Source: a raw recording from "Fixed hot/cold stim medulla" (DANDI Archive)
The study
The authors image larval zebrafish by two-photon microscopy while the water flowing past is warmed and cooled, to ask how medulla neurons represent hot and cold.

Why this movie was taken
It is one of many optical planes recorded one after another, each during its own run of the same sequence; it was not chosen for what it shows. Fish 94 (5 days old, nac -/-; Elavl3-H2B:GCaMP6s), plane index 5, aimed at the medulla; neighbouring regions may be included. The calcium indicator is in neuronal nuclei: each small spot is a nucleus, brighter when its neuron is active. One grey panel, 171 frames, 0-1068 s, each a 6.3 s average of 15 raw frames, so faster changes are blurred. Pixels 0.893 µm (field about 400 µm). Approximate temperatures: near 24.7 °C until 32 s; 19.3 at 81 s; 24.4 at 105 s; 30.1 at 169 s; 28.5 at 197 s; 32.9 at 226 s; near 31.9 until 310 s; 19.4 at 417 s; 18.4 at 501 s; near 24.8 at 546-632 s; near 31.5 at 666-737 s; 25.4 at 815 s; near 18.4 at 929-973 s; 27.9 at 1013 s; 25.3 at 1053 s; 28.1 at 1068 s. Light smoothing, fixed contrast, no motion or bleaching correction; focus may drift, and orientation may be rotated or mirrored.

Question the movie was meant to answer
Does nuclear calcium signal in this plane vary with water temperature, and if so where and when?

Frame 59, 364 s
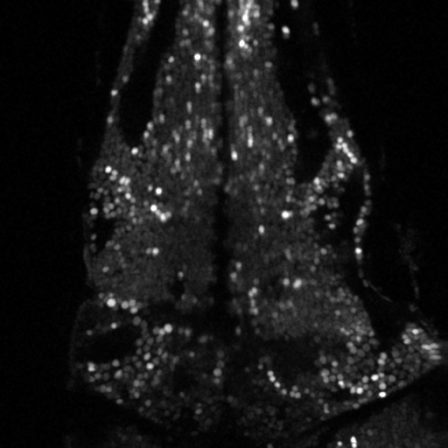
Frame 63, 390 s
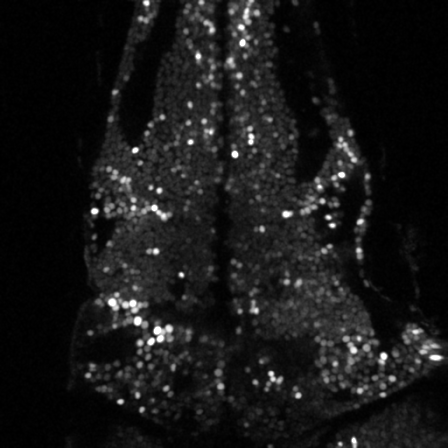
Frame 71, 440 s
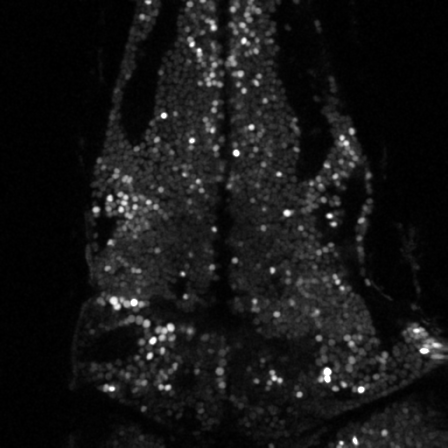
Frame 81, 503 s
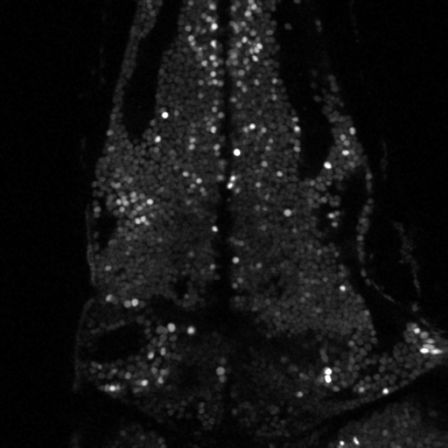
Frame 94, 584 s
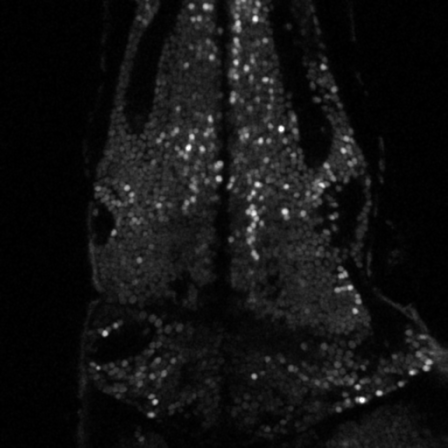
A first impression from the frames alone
A single medullary neuron, missed in the notes, appears to signal cold level without adapting. Seen: a nucleus at nearly the same site is bright at 88-94 s, at 427-515 s and at 942-980 s, and absent or dim at 119, 547 and 1005 s. It is dim or barely visible at 390-396 s, bright by 427 s near 19 °C, and holds to 515 s while most lateral and broad-end neurons fade. At 94 s it is bright while most neighbours dim. Inference: it may be a tonic cold-level neuron inside the target region, like the broad-end pair but about 150 µm or more away from it. Sustained cold would then be carried by sparse, scattered cells beside a large adapting population. Slow nuclear calcium decay alone does not explain steady brightness for about 90 s.

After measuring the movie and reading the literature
A cold-active hindbrain nucleus also lights in heat
In one young zebrafish, a cell nucleus picked out as a steady cold signaller does stay bright in the cold, but its position is also bright in warm water, other nuclei also hold steady in the cold, and its complete disappearance at in-between temperatures coincides with the microscope losing focus.

What cannot be tested comes first: whether the cold and warm spots are one nucleus in depth, and whether the warm signal is thermal or comes with movement. There is no z-stack, second marker or behaviour record.

The reader picked one nucleus beside the tip of the left pocket as a non-adapting cold-level neuron. It is real: at (164,115), bright in 3 of 3 cold exposures in the same tissue slice (similarity 0.86-0.91) [10,13]. It holds through the long cold exposure. Every plateau frame is clipped by the display, but a clip-aware fit shows no decay at 427-508 s [13,16].

Three results narrow the claim. First, the site is also bright in 2 of 2 hot holds (peak 140-243, against 47-91 at 841-866 s near 24.5 °C), and its flux in heat is close to that in cold [13,20,29]. It fades in place as water cools, with the centre steady within 0.2 px in cooling frames. Over all bright hot frames, though, the centre scatters (SD 1.3 px) and focus similarity is only 0.62, so a second nucleus at another depth remains possible [28].

Second, the blanks at 119, 547 and 1005 s coincide with loss of focus. The 553-590 s view resembles plane 4 more than plane 5's own cold plateau [12,13]. Focus is not everything: at 841-866 s, in near-matched focus, the nucleus is visible but dim [20]. Nor is neutral brightness fixed: it reached 136 at 24.7 °C within the first 32 s and 113 at 603 s [13].

Third, it is not singular. Of 129 spots bright at 440-471 s, 49 stay bright to 502 s and are bright in the last cold exposure; 21-73 do so in each of five other movies [16]. These counts have no focus screen. The median spot does fade (late/early 0.67), as the reader said [16]. Bright-in-both spots number 9 of 99 testable here, including the broad-end pair offered as a cold-level comparison. In other fish they are 6 of 116 and 1 of 83; stricter focus leaves 4 of 84 and 0 of 62, and a threefold criterion leaves 2 of 99 here [25,28]. This nucleus passes threefold at the loose focus cut and just fails it at a stricter one [28].

Could processing have made it? Averaging to 6.3 s blurs moving hot frames and lowers peaks; clipping flattens the plateau; single-plane imaging without depth correction can swap nuclei. None makes heat brightness at this site from nothing. Streaking and displacement did not track brightness in heat (0.19 and 0.05), a weak test of movement [29].

No source paper was found; the record reports no tuning [2]. The nearest paper opened is on mouse lamina I neurons, where 16 of 60 cold cells also respond to heat and most adapt to steady cold [26]. What is left as new is only the setting and the sustained cold activity. A cold-level code is not supported; activity at both extremes is the likelier reading.

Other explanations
1. The nucleus enters the plane only in cold (focus artefact alone): about 5%. For: focus at 119, 547 and 1005 s really has moved [12,13]. Against: bright in heat at lower similarity, dim at 841-866 s at higher similarity [13,20].
2. Two nuclei stacked in depth, one cold and one warm: about 30%. For: the hot view is a somewhat different slice, centre scatter is larger, and a companion at about (162,110) also lights [11,13,28]. Against: the spot fades in place during cooling with the same centre within 0.2 px [20,28]. Only a z-stack decides.
3. Cold-level neuron (the reader's reading): about 5%. Against: heat brightness [5,13,29].
4. Movement or arousal driving the heat part (a cause, compatible with the best explanation): about 35%. For: hot frames are streaked (anisotropy 0.89 against 1.00 in cold). Against, weakly: in hot frames brightness does not follow streaking (0.19; flux 0.21) or frame-to-frame displacement (0.05) [29]. These are poor proxies; behaviour is not recorded.
5. Clipping makes the plateau flat: partly true; the clip-aware fit still shows no decay at 427-508 s [13,16].

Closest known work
PMC8374708 (opened, passages read), mouse spinal lamina I projection neurons. Same: central cold-activated neurons, 16 of 60 of which also respond to heat; most cold responses decline at stable cold. Differs: mouse spinal cord, mostly noxious heat. Left as new: only the setting (larval zebrafish hindbrain, 18-33 °C) and sustained activity in cold.
PMC10624821 (not opened, abstract only), Drosophila: ON responses to heating or cooling. Same: responses irrespective of direction. Differs: transient, fly.
PMC8996001 (not opened, abstract only), larval zebrafish: hypothermia as anaesthetic. Same: cold in larvae. Differs: no thermal tuning.

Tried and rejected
Missing tests that cannot be run here: depth identity (no z-stack or reference channel) and movement (no behaviour record). Search for the nucleus in planes 4 and 1: no match; plane 1 is too far (similarity about 0.1), and plane 4 never reaches plane 5's cold view (0.28 or less) [12]. Mirror partner: (296,149) is in the list of spots bright in both, but the tissue is tilted, so partnership is not testable [25]. Stricter thresholds removed the single fish 85 case and left 2 of 99 here at 3x [28]. The steady-cold counts select spots already bright at 440-471 s, have no focus screen and include clipped spots [16]. My first draft said hot and cold centres agree within about 1 px; that holds for well-focused and cooling frames, not for all hot frames [28].

